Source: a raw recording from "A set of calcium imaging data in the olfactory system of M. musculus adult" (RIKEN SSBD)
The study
In vivo two-photon GCaMP imaging at several levels of the adult mouse olfactory system, comparing activity during nasal airflow (natural breathing, artificial sniffing or continuous flow) and during odors at several dilutions.

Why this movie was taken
It is one trial of a concentration series that includes valeraldehyde dilutions, benzaldehyde and a no-odor blank; this one is valeraldehyde 1:8100 (odor and dilution inferred from the file label). The mouse is tracheotomized, with artificial sniffing at one cycle per 0.6 s (inferred). GCaMP3 reports calcium in mitral/tufted cells, inferred to be dendrites in glomeruli. Both panels show the same 509 x 24 µm strip, 0.66 µm per pixel. Top: gray fluorescence, fixed contrast, lightly smoothed. Bottom: dF/F against the mean of 48-53 s, 4 µm blur: black no change, red +30%, yellow +80%, white +150% or more, blue -25%, cyan -50%. 207 frames, 0.106 s apart, each the mean of 3 scans, cover 48.0-69.8 s of a 73 s recording. Stimulus times are not recorded; onset near 55 s is inferred from sampled trials of the series. Offset is unknown. There is no motion or bleaching correction, and detector offset is not subtracted.

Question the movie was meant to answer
Does mitral/tufted cell calcium in this strip change around the presumed odor time at this dilution, where and when, and does any signal follow the sniff cycle?

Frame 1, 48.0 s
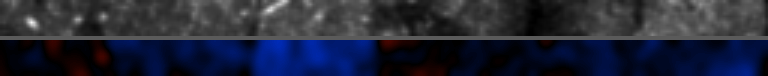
Mitral and tufted cells, the output neurons of the olfactory bulb, probably send their apical dendritic tufts into the glomeruli crossed by this strip. Each glomerulus collects axons from sensory neurons expressing one odorant receptor, whose glutamate excites the tufts, while periglomerular and other local interneurons limit that drive. Calcium entering during synaptic input and spiking brightens GCaMP3, a slow, indirect readout of firing. Nasal airflow alone can drive this pathway, since many sensory neurons are also mechanosensitive. Here the tracheotomy separates breathing from the artificial sniff, so the trial can ask whether dilute valeraldehyde adds to or reshapes any sniff-driven rhythm.

The tissue is now in its pre-odor period, but it is not uniform. Patches of diffusely fluorescent neuropil, probably glomeruli, are separated by darker gaps, with a few bright spots and a short streak that may be cell bodies or dendrites. One central domain about 80 µm wide, the size of a glomerulus, sits clearly below its own baseline mean with sharp borders, and its neighbours dip only weakly. That domain's dendrites are probably in a trough of fluctuating activity, perhaps between sniffs, though one frame cannot show a rhythm. Small rises near the bright spots at one end could be slight tissue movement.

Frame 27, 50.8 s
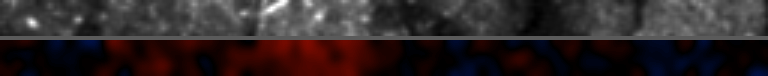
The central glomerulus is cycling before any odor is presumed to arrive, which supports the earlier guess that its dip was a trough. Its dendritic calcium swings between highs of about 5-14% above baseline at 48.2, 48.9, 49.5, 50.0 and 50.7 s and lows of about 9-13% below at 48.5, 49.2, 49.8 and 50.3 s. The spacing is 0.6 s, the inferred artificial sniff, and every cycle is present. The adjoining neuropil toward the bright cell-like spots swings in step at about two thirds of the size, and a domain near the far end at about half, while the far-end neuropil has no steady rhythm and is slightly up when the centre is down at 49.8 s.

Probably each sniff briefly drives mechanosensitive input to the tufts, then calcium is cleared between sniffs. In other work, airflow alone drives sensory axons in about half of all glomeruli, with strengths that differ between them [PMC13116878], so unequal swings fit differing receptor mechanosensitivity, or local inhibition. The bright spots and streak hold their positions and the domain's edges stay sharp, which argues against lateral movement, but pulsing in depth remains possible.

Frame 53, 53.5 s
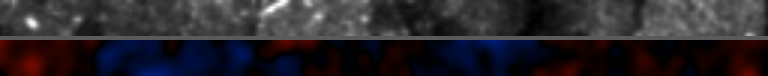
The central glomerulus keeps following the sniff without missing a beat. Its dendritic calcium is high at 51.3, 51.8, 52.4 and 53.1 s, about 7-11% above baseline, and low at 51.0, 51.6, 52.1, 52.8 and 53.4 s, about 8-10% below. It is back near baseline at 53.5 s. The adjoining neuropil rises and falls at nearly the same moments, peaking with the centre at 51.2-51.3 s and sharing the troughs. Its highs shrink from about 8% to 1% above baseline by 53.1 s, however, although its lows do not, so the two share their timing but not their strength.

The sniff probably paces both glomeruli while their receptor types, input strength or local inhibition set the size of each response. The smaller domain near the far end peaks up to about 0.1 s before the centre, so input timing may differ slightly too. The bright spots dim in the troughs with the tissue around them. They could be calcium-filled cells or dendrites following the sniff, but pulsatile movement in depth could also contribute; the far end's lack of a regular rhythm argues against a uniform artefact.

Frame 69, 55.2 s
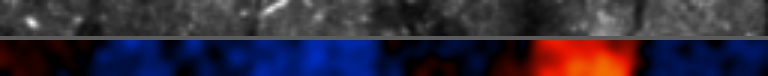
One glomerulus near the far end has just been strongly recruited: its mitral/tufted dendrites go from slightly below baseline at 55.1 s to about 33% above it by 55.2 s, near 50% in the brightest part. It spans about 60-65 µm and stops sharply at the thin dark gap before the far-end neuropil, which is slightly below baseline. Until now this domain only pulsed by about 5% with each sniff. Timing near the presumed onset suggests valeraldehyde activating this glomerulus's receptor type, and in the no-odor trial of the same strip it stays at its trough at this moment. Landmarks stay in place while neighbours dim, so movement is an unlikely cause.

The rise includes dim tissue earlier treated as a gap, which is probably part of this glomerulus with low resting fluorescence.

The central glomerulus keeps its sniff rhythm: up at 53.7, 54.2 and 54.9 s, down at 53.9, 54.6 and 55.2 s. Its present dip of about 13% is on schedule and as deep as its deepest earlier troughs, so it need not be odor-driven lateral inhibition.

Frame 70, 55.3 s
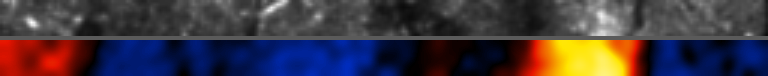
Valeraldehyde is now probably driving a second glomerulus as well. Mitral/tufted dendrites in the end domain with the bright cell-like spots go from almost baseline to roughly 20-30% above it in about 0.1 s, while the first recruited glomerulus climbs to about 80%, and 100% in its brightest parts. Two domains some 360 µm apart rise almost together, with no such rise between them, so a shared sensory drive is likelier than a local spontaneous burst. A sniff alone does not produce this pair of rises: in the no-odor trial of the same strip both domains are slightly below baseline at this moment.

The second rise is diffuse through the neuropil and weaker around the steady bright spot, so it looks dendritic rather than a shift of that spot. The end domain also starts about 0.1 s later at the stronger 1:2700 dilution. That fits a receptor with lower affinity for valeraldehyde or a slower input, or just a smaller signal becoming visible later through slow GCaMP3.

The central glomerulus and far-end neuropil stay slightly below baseline without clearly deepening, so lateral inhibition still cannot be separated from an ordinary sniff trough.

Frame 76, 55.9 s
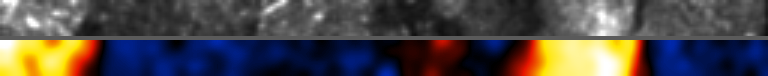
Two odor-recruited glomeruli are now building their responses in steps, probably one per sniff. Their mitral/tufted dendrites rise until 55.4-55.5 s, sag by 55.6 s, then climb again to 55.9 s. The glomerulus near the far end goes from about 100% to 80%, then to almost 120%, with its core near 150%. The end domain sags from about 50% to 40%, then reaches 90%, more in places. The second rise comes 0.5-0.6 s after the first, close to the inferred cycle. Each inhalation probably delivers a new burst of sensory glutamate before calcium and slow GCaMP3 have recovered, so the steps add up.

The central glomerulus nearly misses a beat: at 55.5 s, when its rhythm predicts a high, it only rises to about 9% below baseline, then falls to 17% below at 55.7 s. This need not be odor-driven inhibition, because the same beat is weak in the no-odor trial of this strip; opening of the odor valve probably disturbs the airflow briefly. The neuropil toward the end domain is a better candidate for suppression by odor. It sinks to about 14% below baseline here, but rises without odor. Weaker sensory input or lateral inhibition could do this. The streak dims at the low, so depth movement may contribute, although the recruited glomeruli rise at that moment.

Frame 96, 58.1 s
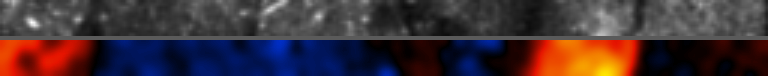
The two recruited glomeruli stop building and now follow every sniff on a declining response. Near the far end, mitral/tufted calcium peaks at 55.9, 56.5, 57.1 and 57.7 s, falling from about 117% to 94%, with troughs at 56.3, 56.8, 57.4 and 58.1 s, from about 71% to 51%. The end domain follows in step, from peaks of about 93% to 61% and troughs of 50% to 27%. Sensory adaptation, presynaptic or local inhibition, or fading odor could each weaken the drive. The end domain also rises by roughly 20-30% in the no-odor trial of this strip, so switching of the odor line, or traces of odor in it, may supply part of its signal.

The central glomerulus keeps its pre-odor timing and almost its full swing, but the swing is shifted down: highs reach only 1-6% above baseline and lows about 11-14% below. The neuropil toward the end domain is shifted down as well, although it is raised without odor. This looks like mild odor-linked suppression riding on an intact airflow rhythm. Lateral inhibition is one possible cause, but in other work suppressed mitral/tufted calcium usually came with reduced glutamate input [PMC8059884], so weaker sensory release is at least as likely. At 57.0 s the recruited glomeruli are high while the centre is low, which makes shared depth movement a poor explanation.

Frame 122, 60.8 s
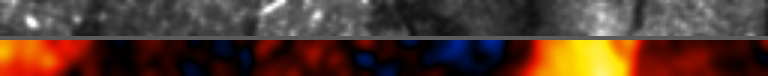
The recruited glomeruli have settled into a sniff-locked response. Near the far end, mitral/tufted calcium peaks at about 83-95% at 58.3, 58.9, 59.5, 60.1 and 60.7 s and falls to about 43-52% in each trough between, a nearly steady plateau. The end domain follows, but its peaks still sink slowly from about 53% to 41%. Continued odor input probably balances adaptation and inhibition, with no sign of odor offset.

The glomerulus near the far end peaks about 0.1-0.2 s before the centre in every cycle: at 59.4 s it is near its peak while the centre is low. Before odor its small airflow rhythm led by only about 0.05 s, and in the no-odor trial of this strip the lead does not grow. Valeraldehyde therefore seems to advance this glomerulus within the sniff, probably because stronger sensory drive brings the dendrites to threshold earlier, while the centre keeps its own phase.

The centre's highs of 1-8% stay below most pre-odor highs and its lows reach 10-16% below baseline, so the mild suppression persists. The dim neuropil beside the strongest glomerulus stays about 3-5% low with little sniff rhythm. The far end is up by several percent, but it varies as much without odor.

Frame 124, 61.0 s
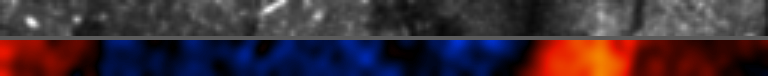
The odor-recruited glomeruli are falling into an inter-sniff trough, and most of the strip falls with them. From 60.8 to 61.0 s, mitral/tufted calcium near the far end drops from about 78% to 41%, and the end domain drops from about 39% to 16%. The centre goes from about 8% above baseline to 8% below, and its neighbouring neuropil also turns negative. The far-end neuropil loses little.

Sensory glutamate release is probably waning between inhalations while calcium is cleared. The low comes 0.6 s after the previous trough and is only slightly deeper, so it is no evidence of odor offset. The recruited glomeruli had already turned down from their peak at 60.7 s while the centre was still reaching its own at 60.8 s, so their lead of about 0.1 s persists; the two simply overlap on the falling side of the cycle. The broad dip could include sniff-timed inhibition, and since the cell-like spot dims too, pulsatile depth movement may deepen it; the nearly steady far end argues against a uniform artefact.

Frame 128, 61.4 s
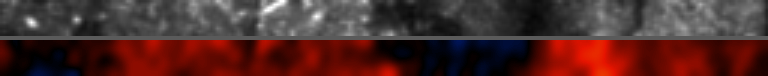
The two odor-recruited glomeruli are losing their drive while the rest of the strip keeps following the sniff, so valeraldehyde has probably stopped arriving. Near the far end, mitral/tufted dendrites manage one small pulse, from about 41% at 61.0 s to 55% at 61.1 s, instead of the usual 80-90%. It turns down about 0.2 s before the next peak is due, and calcium falls to about 26% by 61.4 s. The end domain has no pulse and sinks almost to baseline. Earlier troughs never went below about 40% near the far end, so this is more than an ordinary trough. A cut-off in mid-inhalation fits loss of odor better than gradual adaptation, which the earlier plateau also argues against.

The centre and its neighbouring neuropil reverse from about 8-12% below baseline at 61.1 s to about 13-14% above at 61.4 s, one cycle after their last high and stronger than any high during the odor response. Airflow-driven input is thus intact, and the mild suppression has lifted. The neuropil reverses from raised to lower only in odor trials' opposite sense, so its release here is probably odor-linked; part of the centre's gain may come from valve closure, since it also grows at this time without odor. The opposite changes argue against shared depth movement.

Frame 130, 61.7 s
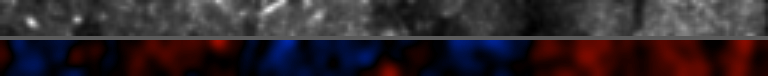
Odor drive to the two recruited glomeruli has probably ended, and their mitral/tufted dendrites are now mainly clearing calcium. Near the far end, calcium falls smoothly from about 26% to 8% above baseline, with no pulse. The end domain slips slightly below baseline. Post-odor inhibition or adapted sensory input could produce this undershoot, but an ordinary sniff trough is also possible.

The centre keeps cycling: it drops from about 13% above baseline to 5% below by 61.7 s, on its way to the next low. Artificial sniffing evidently continues, so loss of odor explains the missing pulse better than loss of airflow. The neuropil toward the end domain falls later and is still about 4% above baseline when the centre is already below it. Its activity may decline more slowly after this sniff, or its average level may have risen as odor suppression lifts. The far-end neuropil retains a weak elevation of about 8%, so recovery is not uniform.

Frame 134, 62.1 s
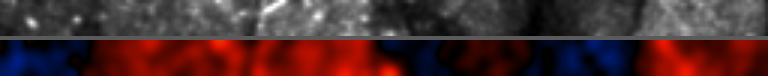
The airflow-driven rhythm continues and strengthens after the presumed odor response, while the two recruited glomeruli are now quiet. Mitral/tufted dendrites in the centre bottom out about 8% below baseline at 61.8 s, cross it at 61.9 s, then jump to about 15-19% above by 62.0-62.1 s, one inferred cycle after the 61.4 s high and the strongest high so far. The neighbouring neuropil rises nearly in step to about 16%. Release from odor-linked suppression could enlarge these responses, but the centre grows at this time without odor too, so restored airflow after valve closure or chance variation is at least as likely there. The dim domain beside the strongest recruited glomerulus also regains a sniff pulse, of about 10%, after lying flat during the odor response.

The recruited glomerulus near the far end loses its last elevation and falls about 5% below baseline, and the end domain sits at a similar level throughout. Neither follows the central rise, so an ordinary trough is now less likely than post-odor suppression, through inhibition or adapted sensory terminals.

The far-end neuropil rises from about 5% to 16%. Swings of this size occur there in the no-odor trial and are not tied to the sniff, so it is probably active on its own schedule.

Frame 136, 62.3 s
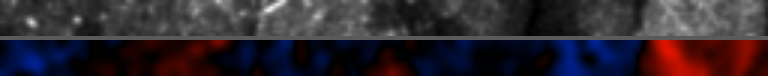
The central glomerulus is ending its latest sniff response on schedule: calcium in its mitral/tufted dendrites falls from about 19% above baseline at 62.1 s to slightly below by 62.3 s, one inferred cycle after the previous low. Airflow-driven glutamate release is probably waning while calcium is cleared. The neuropil toward the end domain falls too, but keeps patches of weak elevation.

The far-end neuropil does not follow this fall, holding about 15-17% above baseline and nearly 25% along its brightest strands. Its rise with the centre at 62.1 s was therefore not shared movement in depth. Release from inhibition after the odor is not needed to explain it, because this region shows bursts of similar size at other times without odor; spontaneous or brain-driven activity in those dendrites is a simpler guess.

Both recruited glomeruli drift to about 6-7% below baseline, outlasting the central high and decline, which supports post-odor suppression over an ordinary sniff trough.

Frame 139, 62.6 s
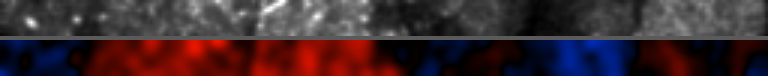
Another inhalation is probably driving the airflow-responsive glomeruli. Mitral/tufted dendrites in the centre are slightly below baseline at 62.4 s, begin to rise at 62.5 s and reach about 17% by 62.6 s, roughly one inferred cycle after their last high. The neuropil toward the end domain climbs in step to about 15%, from its leftover elevation.

The far-end neuropil does the opposite, falling steadily from about 12% to 3%, with small patches at baseline. It therefore does not repeat the joint rise seen at 62.1 s, which looks like one slow burst clearing rather than a sniff response. These opposite changes, with landmarks in place, argue against shared movement in depth.

The recruited glomerulus near the far end sinks to about 10% below baseline through another central rise, with no pulse of its own. Before the odor it pulsed by about 5% with each sniff, and in the no-odor trial it still does at this time, so its airflow response has been lost along with its odor drive. Adapted sensory terminals, inhibition or a hyperpolarised dendrite could do this. The end domain stays about 3-4% low.

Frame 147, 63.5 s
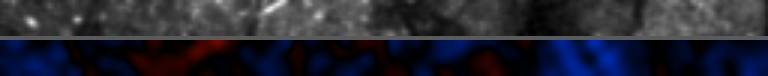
The airflow rhythm completes another full cycle at undiminished strength. Mitral/tufted dendrites in the central glomerulus hold about 15% above baseline at 62.7 s, dip to 6% below at 62.9 s, climb through 11% at 63.1 s to about 17% at 63.2 s, and return to just below baseline by 63.5 s. Successive highs are 0.6 s apart, matching the inferred sniff, and as strong as the one before. The neuropil toward the end domain peaks at the same moment, at about 16%, but only falls to baseline between sniffs, so its average level is raised; release from odor-linked suppression may explain this.

The far-end neuropil dips slightly at 62.9 s and rises by only a few percent with the centre, so its coupling to the sniff is weak. The streak and bright spots dim in the shared dip, so depth movement may contribute.

The recruited glomerulus near the far end stays about 10% below baseline without a pulse, extending its probable post-odor suppression. The end domain also remains slightly low.

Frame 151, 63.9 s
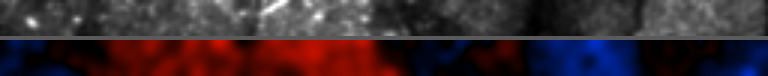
Another sniff response arrives on schedule and at full strength. Mitral/tufted dendrites in the central glomerulus sit about 7% below baseline at 63.6 s, return to it at 63.7 s, then jump to about 13% above at 63.8 s and 17% by 63.9 s, 0.6 s after the last high and equal to it. The sharp rise fits a synchronous burst of sensory input. The neuropil toward the end domain is already weakly up at 63.7 s because it fell less far between sniffs, and it reaches about 12%. The dim domain beside the strongest recruited glomerulus also pulses, by about 8%, peaking at 63.8 s.

The recruited glomerulus near the far end stays about 10% below baseline throughout, with no pulse. Lasting focus drift is an unlikely cause, since drift would not erase the sniff rhythm there while sparing its neighbours, and in the no-odor trial this glomerulus neither dips nor loses its rhythm. Inhibition, adapted terminals or an after-hyperpolarisation remain possible. The end domain comes close to baseline at 63.7-63.8 s, then dips slightly. The far-end neuropil only returns from a shallow dip to about baseline, so the central rise is not a uniform artefact.

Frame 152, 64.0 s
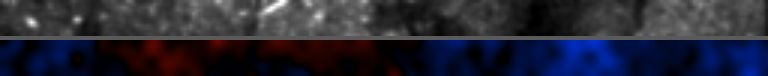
The central glomerulus is coming off its sniff peak, on schedule for a trough near 64.2 s. Calcium in its mitral/tufted dendrites falls from about 17% above baseline to 3% in a single 0.1 s step, and the neuropil toward the end domain falls from about 12% to 3%. Airflow-driven glutamate release is probably waning while calcium is cleared.

This step is the steepest so far, but falls of about 9-12% in 0.1 s occur in most earlier cycles and also without odor, so it belongs to the normal rhythm rather than to one sudden movement. It is faster than the roughly 0.4 s clearance seen in the strongest glomerulus after the odor. Sniff-timed inhibition of the dendrites may therefore speed the decline, or a small pulse in depth may add to it. The far-end neuropil and the dim domain beside the strongest recruited glomerulus also slip by about 5%, which leaves room for a small shared component. The recruited glomerulus near the far end, already about 11% below baseline, barely changes, so this step is not evidence of stronger post-odor suppression.

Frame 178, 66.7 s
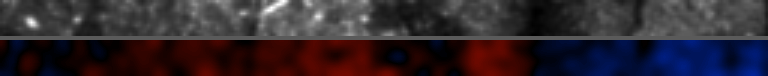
The recruited glomerulus near the far end is starting to recover from its post-odor suppression. Its mitral/tufted dendrites stay about 10-13% below baseline until 66.0 s with hardly any sniff modulation, then begin to pulse again: about 7% below at 66.2 s, back to 13% below at 66.5 s, and 5% below at 66.7 s. The returning rhythm, about 4-5 s after odor drive probably ended, says more than the level at one moment, because airflow seems able to drive these dendrites again. Fading inhibition or recovering sensory terminals could explain this. The end domain is about 2-7% low until 66.0 s and near baseline afterwards.

The centre has not missed a sniff, with highs of about 12-15% at 64.4, 65.0, 65.6, 66.2 s and about 9% and rising at 66.7 s, and lows of 8-9% below baseline between most of them.

The dim domain beside the strongest glomerulus pulses too, reaching about 9-10% above baseline at 65.6 and 66.7 s and returning to baseline or slightly below in between. These are sniff responses rather than a lasting release. The far-end neuropil is about 9% low at 66.7 s while the centre is high, which argues against uniform movement; a similar slow decline occurs without odor, so drift or bleaching may cause it.

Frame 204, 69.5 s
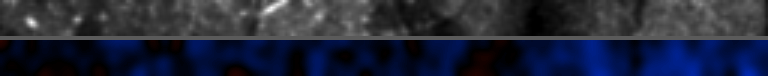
The bulb has settled into a post-odor state in which airflow drives the central glomerulus but valeraldehyde no longer acts. Calcium in its mitral/tufted dendrites peaks about 12-18% above baseline at 66.8, 67.4, 68.0, 68.6 and 69.2 s and falls to about 4-9% below between sniffs, back near such a low at 69.5 s. The neighbouring neuropil follows in step.

The recruited glomerulus near the far end has regained a small sniff rhythm: it comes within about 1-2% of baseline at 68.0, 68.5 and 69.2 s and is about 8-9% low in the troughs. The swing is about two thirds of its pre-odor size and lies about 5% lower, so its airflow response is returning before its baseline has fully recovered. The end domain stays around baseline.

The dim domain pulses with each sniff to about 9-16% above baseline and stays near or above it in most troughs. A similar late rise follows the stronger 1:2700 trial but not the no-odor trial, so it is probably a consequence of the odor, perhaps rebound after suppression. The far-end neuropil stays about 8% low on average. It also ends low without odor, so slow drift or bleaching is the likelier cause there.

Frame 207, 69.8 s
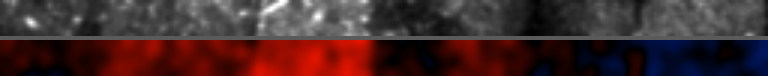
Another inhalation is probably driving the airflow-responsive glomeruli as the record ends. Calcium in the central mitral/tufted dendrites climbs from about 4% below baseline at 69.5 s, through baseline at 69.6 s, to about 23% above by 69.8 s, as the 0.6 s cycle predicts. The neuropil toward the end domain rises more weakly, to about 13%, and the dim domain beside the strongest recruited glomerulus gains about 10%, following the sniff on top of its raised level.

The recruited glomerulus near the far end rises from about 9% below baseline only to baseline, a sniff pulse of about its pre-odor size. The end domain gains slightly. Airflow at this moment evokes nothing like their odor response. The far-end neuropil also becomes less depressed, so some of this last rise is widely shared.

The broad rise and brighter streak allow some depth movement, but the sharp border between the centre and nearly unchanged tissue beside it favours glomerulus-specific input. Valeraldehyde thus probably recruited two glomeruli transiently, while airflow coupling in the centre outlasted it.

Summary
Mitral/tufted dendrites collect glutamate from sensory axons within glomeruli. Local interneurons limit this drive, and GCaMP3 reports the resulting calcium. Before odor (48-55 s), the central glomerulus swings about 10% either side of baseline every 0.6 s, the inferred sniff; neighbouring neuropil and, more weakly, a glomerulus near the far end follow, so airflow probably drives them. At 55.2-55.3 s two glomeruli about 360 µm apart are recruited, that one and the end domain with the cell-like spots. They climb in two sniff-sized steps to about 117% and 93% above baseline by 55.9 s, decline, and keep pulsing with every sniff until 60.7 s. After a cut-short pulse at 61.1 s their drive collapses, and the far-end one reaches about 8% by 61.7 s while the centre keeps cycling, so odor, not airflow, was probably lost. During the response the centre and its neuropil keep their rhythm but sit about 5-6% lower, and both rise once odor ends. The far-end glomerulus then stays about 10% below baseline, almost without sniff rhythm, until about 66 s, and its rhythm partly returns by the end.

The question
Largely yes. Calcium changes near the presumed odor time in two glomeruli: they rise from 55.2-55.3 s, peak near 55.9 s and fall after 60.7 s. The stronger one rises only about 5% in the inferred no-odor trial of the same strip, and it responds similarly at 1:2700, so valeraldehyde is its likely cause, although stimulus times are not recorded. The end domain is less clear-cut: it rises by about 17% (up to 31%) without odor, against about 45% (up to 93%) here, so valve switching or traces of odor may supply part of it. A signal follows a 0.6 s cycle throughout the record in the centre (period 0.599 s, no missing cycle except a weak beat at 55.5 s that also fails without odor) and in both recruited glomeruli during the response. Without a sniff trace, locking to the sniff itself is inferred. The tissue shifts sideways by less than 0.1 µm with this rhythm; pulsatile depth movement cannot be excluded, but it cannot explain glomeruli moving in opposite directions.

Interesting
1. Odor advances the strongest responder within the sniff. Its weak airflow rhythm leads the centre by about 0.04 s before odor and by about 0.14 s during it; the same shift appears at 1:2700 and not without odor, while the centre's phase stays put. Stronger sensory drive may bring the dendrites to threshold earlier. Fairly sure of the shift, though frames are 0.1 s apart. Test with a recorded sniff trace, faster imaging and sensory-axon imaging in the same glomerulus.

2. After odor, that glomerulus loses its airflow rhythm (about 1% against 5% before) as well as sitting 10% low for about 4 s. The 1:2700 trial repeats this and the no-odor trial does not, so drift is unlikely. Adapted terminals would explain both losses simply; inhibition or an after-hyperpolarisation could too. Sure of the effect, unsure of the cause. Image sensory terminals after odor, then block GABA receptors locally.

3. The centre and neighbouring neuropil are shifted down during odor with their sniff swing nearly intact (centre -5% here, about +3% without odor; neuropil -6% against +10%). This could be lateral inhibition, but in other work suppressed mitral/tufted calcium usually came with reduced glutamate input [PMC8059884]. Moderately sure, as each condition is one trial. Image glutamate and calcium together across repeats. The dim domain beside the strongest responder also ends about 6% high in both odor trials but not without odor, a possible rebound of low confidence.

